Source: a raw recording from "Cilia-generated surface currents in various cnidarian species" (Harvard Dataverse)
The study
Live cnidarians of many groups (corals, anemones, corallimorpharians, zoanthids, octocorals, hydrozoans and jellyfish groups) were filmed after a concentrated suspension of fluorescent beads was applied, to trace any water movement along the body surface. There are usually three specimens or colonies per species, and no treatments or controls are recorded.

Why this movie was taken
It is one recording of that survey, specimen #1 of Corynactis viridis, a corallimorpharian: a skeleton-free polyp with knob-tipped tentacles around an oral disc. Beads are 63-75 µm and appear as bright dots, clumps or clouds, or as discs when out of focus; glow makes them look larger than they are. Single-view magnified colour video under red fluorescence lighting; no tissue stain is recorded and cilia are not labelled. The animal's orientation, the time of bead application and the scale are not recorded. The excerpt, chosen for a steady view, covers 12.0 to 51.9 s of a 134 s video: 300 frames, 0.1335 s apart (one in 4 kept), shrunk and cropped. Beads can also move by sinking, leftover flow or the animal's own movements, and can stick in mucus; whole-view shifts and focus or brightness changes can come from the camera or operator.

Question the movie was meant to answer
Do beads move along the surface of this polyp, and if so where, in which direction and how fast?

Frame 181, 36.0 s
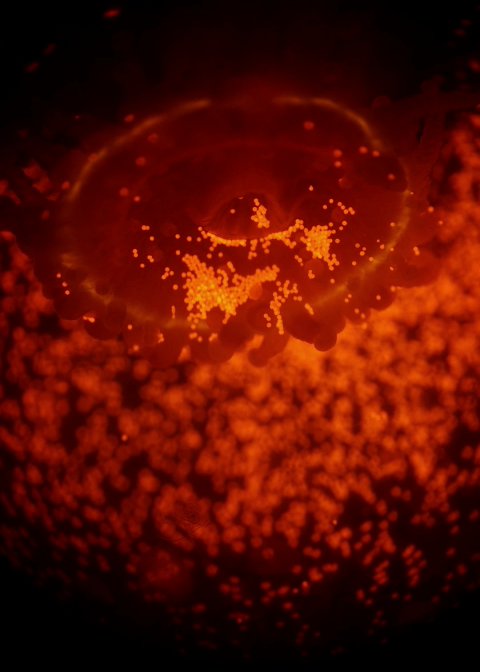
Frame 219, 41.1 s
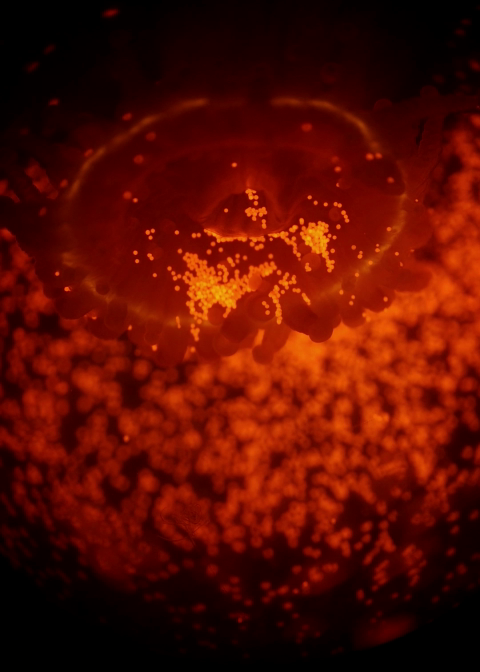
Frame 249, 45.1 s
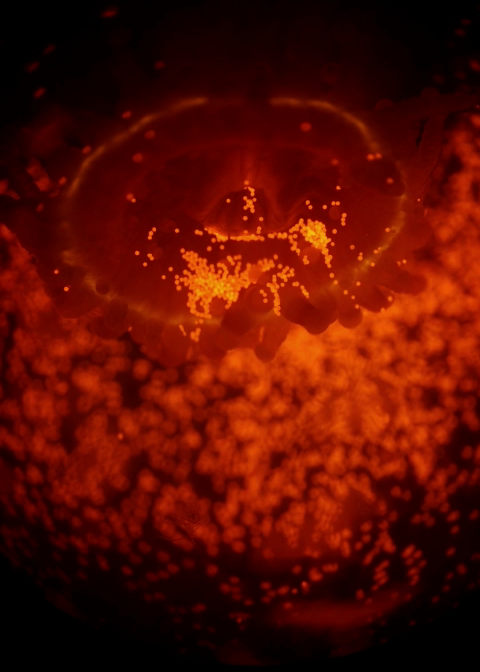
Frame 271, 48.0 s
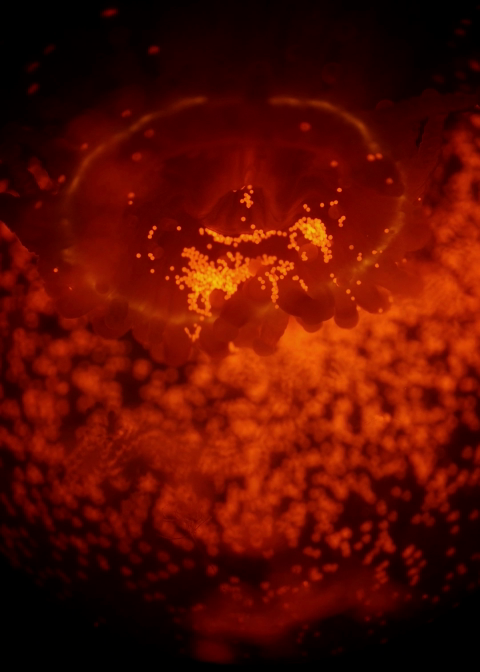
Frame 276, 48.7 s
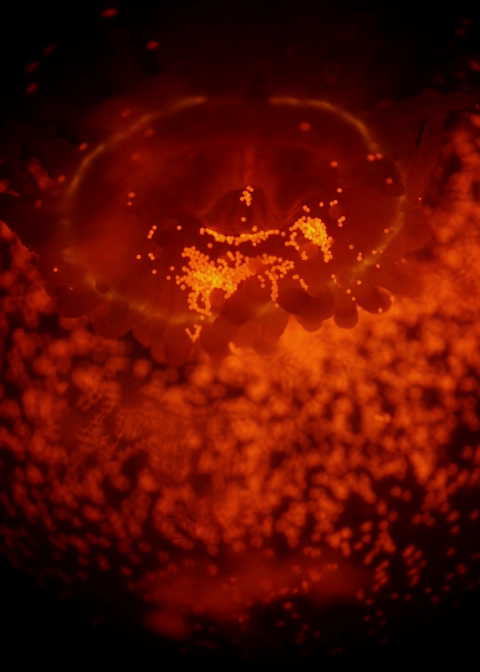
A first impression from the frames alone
Mouth swelling loads beads in discrete packets from a stored string, with pauses between. Seen: beads gather in a nearly continuous string at the base of the swelling. Groups then leave together at about 32, 35-37, 42-44, 45.5 and 50.6 s, while neighbouring string beads and the clumps hardly move. Packets start fast and slow below the crest. Steady ciliary beating alone would be expected to give a steadier trickle. Inference: the groove may act as a store that releases when a mucus strand reaches a critical load, when a fold opens, or when ciliary drive switches. The background expects transport but not store-and-release feeding.

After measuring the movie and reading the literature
Beads shuttle both ways at one polyp's mouth
In one polyp, beads collect in a line at the foot of the mouth swelling and jump up its near face singly or in stuck-together rafts, but seven tracked beads slid back to the line, and the timing of the jumps could not be told from chance.

The timing test, which the packet claim needs, came out against it: 26 tracked departures could not be told from chance (Fano 1.07-1.40, p 0.23-0.41), and 13 of 26 fall inside the listed windows, which cover 65 of 153 frames. The test had power of about 0.9 at the finest bins but little at coarser ones, and the tracker misses beads inside rafts. Timed packets are therefore not shown rather than firmly excluded. Whether release follows local string thickness or a fold was not tested.

Much of what the first reader saw is real. In this Corynactis viridis polyp, beads carried over the disc stop at the foot of the mouth swelling and line up. The line grows from about 20 to 31 bead-equivalents; from about 31.5 s the near face then fills from 2-3 to about 27 within six seconds. Fast launches reach 4-5 px per frame and slow below the crest, while tissue creases move only 0.1-0.25 px per frame. Yet the median speed just above the rim is close to zero, because beads also stall there or come back.

Groups form visibly, but many are touching beads crossing as a raft or a drawn-out chain, partly fed from the neighbouring clump. String area stays near 31 through the releases at frames 151-185.

Two features were overlooked. For about 10 s, 16 of 17 launches, or 6 of 7 episodes, used one spot about 12 px wide (p = 0.004 against the string's own beads). That period was chosen after the fact, one launch lay elsewhere, and the spot differs before and after. Second, 7 of 13 flagged down-crossings are clear falls back to the rim, in four episodes (seen); the others are shallow, marginal or tracking errors.

The most economical reading is a leaky border with a local fast lane and cohesion among beads. Cilia and mucus are not seen, so the cause is inference. The beads are dense and the orientation unknown, so sinking or an eddy could produce the returns; a face current that varies in time is also open. A single oblique view cannot tell sliding on the face from drifting above it, and keeping one frame in four undercounts launches.

All this is one animal. Two other specimens, seen nearly face-on, drain straight into the slit with no rim string (0 of 2).

The source paper already reports flow to the mouth, an isolated mouth area, and inward and outward movement with turbulence near mouths (PMC13111671); a black coral paper reports vortices and occasional ejection at the mouth (PMC13319206). What is left as new is local detail, not found in a limited search. Full-rate tracking of the whole video would settle the timing.

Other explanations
1) Regulated store-and-release (critical mucus load, fold opening, ciliary switching), about 0.15. For: the string fills for about 7 s before main loading, and the tracker's undercount and low power leave room. Against: timing test not significant; string area stays 30-31 through the releases at frames 151-185, although resupply from the right clump could hide a loss; beads return. Local string thickness or fold opening at each release was not tested.
2) Current on the near face that varies in time, about 0.15. For: mean low-face velocity +1.48 px/frame at frames 254-257 and -1.39, -1.23 at 262-269. Against: only 2-5 beads per window, and at frames 98-102 one bead rises while two sink.
3) Sinking or residual eddy producing the returns, about 0.12. Methods call the beads dense enough to settle on the surface; orientation is unknown and blurred clouds drift by. It does not explain the fast launches. Not testable here.
4) Tissue carrying the beads: under 0.03 for launches.
PROJECTION/EXCERPT: a single oblique view cannot separate sliding on the face from moving above it, so some 'returns' may be beads in water over the face; frame skipping makes launch steps as large as a bead, so launches are undercounted; the chosen window could miss long intervals.

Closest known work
Nearest, opened: PMC13111671 (source). Same: species, beads, flow to the mouth, barrier around it, inward and outward movement and turbulence near mouths. Left as new: only the detail in one animal of a rim string, raft crossing, a temporary local port and 7 tracked returns.
PMC13319206, opened by passages: black corals; ciliary flow up to the mouth, vortices, particles carried in and occasionally ejected. Same: two-way particle traffic at an anthozoan mouth. Differs: other order, microalgal tracer, no rim accumulation.
PMC8795188, not opened (abstract): microplastics stay long on Stylophora through adhesion and examination; loosely related.
From memory only: classical accounts of ciliary reversal at sea anemone lips; searches returned none.

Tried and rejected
- First tracker lost beads in rafts; the second still undercounts and missed the x 213 launch that the first found.
- My earlier statement that all launches at frames 151-223 used one spot: corrected to 16 of 17 launches, 6 of 7 episodes.
- 13 down-crossings as returns: cut to 7 after checking each.
- Steady one-way loading: rejected because of those returns.
- Tissue carrying: rejected for launches.
- Duplicate frames: none.
- Timed packets: not significant, with power simulated.
- A clean switch of face flow from down early to up late: rejected, both directions occur in both halves.
- Cumulative tissue drift (about 20 px) not used as an absolute value, since pairwise errors add.

